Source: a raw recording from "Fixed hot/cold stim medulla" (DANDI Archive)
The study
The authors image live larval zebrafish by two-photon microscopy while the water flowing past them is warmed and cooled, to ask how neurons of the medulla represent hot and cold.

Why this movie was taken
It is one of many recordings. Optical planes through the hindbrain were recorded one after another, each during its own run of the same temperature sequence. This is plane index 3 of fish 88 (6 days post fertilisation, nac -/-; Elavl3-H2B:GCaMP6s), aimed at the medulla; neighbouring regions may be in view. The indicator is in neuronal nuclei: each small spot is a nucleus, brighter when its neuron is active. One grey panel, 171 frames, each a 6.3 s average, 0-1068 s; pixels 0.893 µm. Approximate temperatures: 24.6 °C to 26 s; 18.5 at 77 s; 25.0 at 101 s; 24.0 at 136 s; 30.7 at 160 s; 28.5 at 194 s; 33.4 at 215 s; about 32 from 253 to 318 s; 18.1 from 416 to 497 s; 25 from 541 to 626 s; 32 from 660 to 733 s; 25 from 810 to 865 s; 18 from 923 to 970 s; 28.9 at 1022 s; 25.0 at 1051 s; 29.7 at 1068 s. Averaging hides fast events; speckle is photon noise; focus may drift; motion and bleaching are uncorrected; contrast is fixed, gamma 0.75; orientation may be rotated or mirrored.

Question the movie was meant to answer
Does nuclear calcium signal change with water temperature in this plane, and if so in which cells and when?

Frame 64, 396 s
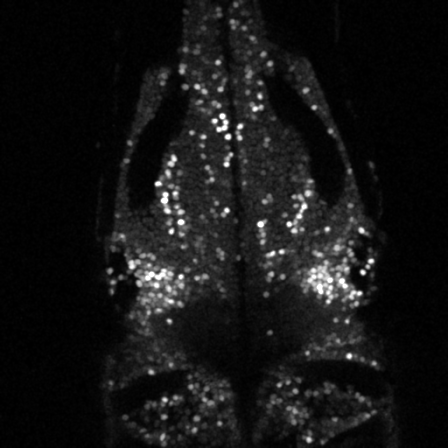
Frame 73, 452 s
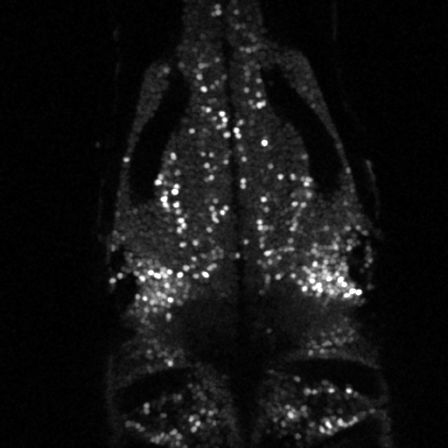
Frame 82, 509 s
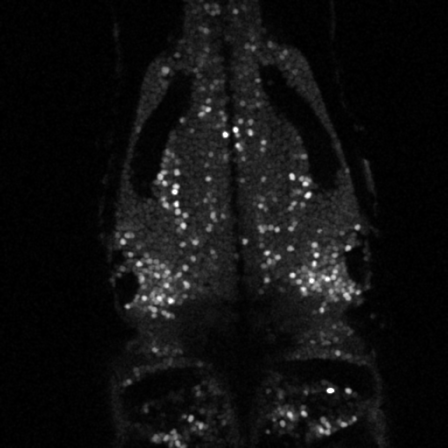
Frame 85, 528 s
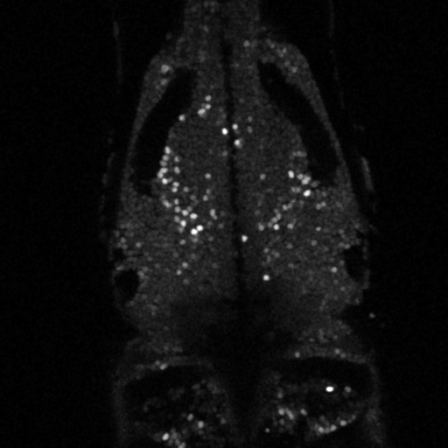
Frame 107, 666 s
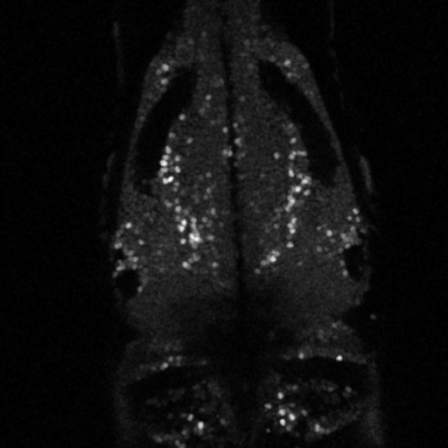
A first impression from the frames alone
Cold-driven rostrolateral neurons have a different response during warming than during cooling at similar water temperature. Seen: both groups are dense at 57-63 s during cooling, but thinned at 515 s and nearly dark at 528 s during warming. The steep fall also occurs at 88-101 s and 974-993 s. The notes report matching tissue outlines for 44-57 s and 515-521 s. Established: nuclear calcium clears slowly, which should keep warming responses too high, not too low. Inference: warming actively suppresses these cells, or they combine absolute cold with cooling rate. Temperatures between listed points are interpolated, and the lag between water and receptor temperature is unknown.

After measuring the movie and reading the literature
Cold-driven brainstem cells quiet early during rewarming
In young zebrafish, paired clusters of cold-driven brainstem cells are brighter at a given cool temperature while the water is cooling than while it warms back up, most clearly after a long stay in the cold, probably because the cells adapt to cold.

Two dense lateral groups at the rostral end of the hindbrain light up whenever the water cools. The reader noticed they are dimmer when the water passes the same temperature on the way back up. That holds. Pairing frames within 1 °C and of matching tissue outline, cooling was brighter in 11 of 11 pairs in this movie, 10 of 11 in a neighbouring plane and 13 of 13 in fish 92: 34 of 35 for these groups, from two fish.

What goes against a sweeping version comes first. On the first ramp, without a dwell in the cold, only about 30 of 53 nuclei are brighter in cooling, against about 47 and 49 on ramps two and three. Box averages on that ramp are even reversed in two other planes of this fish. A stricter pairing that allowed only equal or warmer cooling frames gave 10 of 11 here but 6 of 11 in the neighbouring plane. The loop is therefore most secure after a long cold stay. All five other movies show it there, though three contain different cold cells.

Focus does move with temperature. Matched frames keep the sign, so drift does not create the loop, but its exact size is uncertain. Averaging over 6.3 s, smoothing and fixed contrast treat both directions alike.

A thermometer trailing the fish by about 15 s could close much of the loop. In three of four movies warm-driven pixels need no such offset while the cold cells do, and the image shift follows recorded temperature at zero lag. In fish 91 warm pixels also prefer an offset, so there the artefact remains open. Slow calcium clearance would push the other way.

The best account is adaptation. Cells fade during the steady cold hold in 8 of 8 boxes, and a model judging cold against recent temperature fits best in four of four movies. A direct rate term is nearly as good and equals it in fish 91. The difference between the two 25 °C plateaus is clear here but negligible in fish 92. The cause is inferred. Active suppression by warming, the reader's first suggestion, is untested and unneeded; the second, cold combined with rate, is close to what the data support.

The behaviour is familiar: mammalian cold endings show cooling excess, silence on warming and hysteresis (PMC4591370). Zebrafish are reported to lack TRPM8 and to compute fast thermal adaptation downstream of the sensory neurons (PMC11105118), which suits adapting cells in the medulla. What remains new is this instance, in this group. The study's own paper could not be read.

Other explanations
1. Recorded temperature lags the fish by about 13-20 s. Serious: it brings the static fit to 0.92 in the main movie. Test run in four movies: warm-driven pixels prefer -5 to +5 s in 3 of 4 (main, plane 1, fish 92; two fish) while cold cells there need +15 to +20 s, and image shift follows recorded temperature best at 0 s (r 0.73-0.78). This argues against it for the paired groups. AGAINST my reading: in fish 91 warm pixels also prefer +15 to +20 s and the shift is uninformative (r 0.28), so it is not excluded there. Warm cells could have their own dynamics. About 10% as the whole explanation.
2. Focus change during warming. Matched frames keep the sign in 34 of 35 pairs for the paired groups. Matching is by 2D outline, so residual depth error may alter the size. About 4%.
3. Absolute cold plus cooling rate, without an adapting state. About 12%; hardly separable from adaptation here.
4. Active inhibition by warming. Not needed, not tested: signal is at its floor. About 25% as a contributor.
5. Fish lagging the water, or slow calcium clearance: wrong sign, about 1%. They may explain the weak ramp 1 loop.
6. Bleaching or direct temperature effect on GCaMP: cannot recover each cycle or depend on direction. About 1%.

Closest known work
PMC4591370 (opened, passages): nearest. Mammalian cold nerve endings fire more on cooling, fall silent on warming, with explicit hysteresis (caption of its Fig 7) modelled by slow TRPM8 desensitisation. Same: direction, early shut-off, adaptation. Differs: peripheral mammalian endings vs central fish neurons.
PMC11105118 (opened, passages): review saying most fish including zebrafish lack TRPM8 and that zebrafish innocuous thermosensory neurons do not adapt over tens of seconds, fast adaptation being computed later. Same: predicts adaptation downstream. Differs: no cold-cell loop in the passages read; its primary source was not readable.
PMC4843090 (opened, passages): insect cold receptors excited by cooling, inhibited by warming.
PMC5392520, PMC11263211 (opened, passages returned not informative). PMC7314653 not in the collection.
Left as new: the loop in this paired cold-driven hindbrain group of larval zebrafish.

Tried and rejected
Absolute temperature alone, a free clock offset, and output-driven desensitisation all fitted worse in-sample than adaptation in all four movies; absolute-plus-rate is close and not rejected. Focus drift tested by outline matching, biased and within 1C. Ramp 1 single-nucleus loop looked for and not found clearly in the main movie. Active suppression could not be tested. RAW-DATA PROCESSING: 6.3 s averaging can blur timing by about 3 s, not 15 s; 0.8 px smoothing and fixed contrast are the same for both directions; gamma was undone; clipping (0.05% of pixels) affects the brightest cells and would shrink the gap. Missing motion correction was handled by in-plane registration; depth by matching only. No excerpting beyond 11 dropped raw frames at the end.

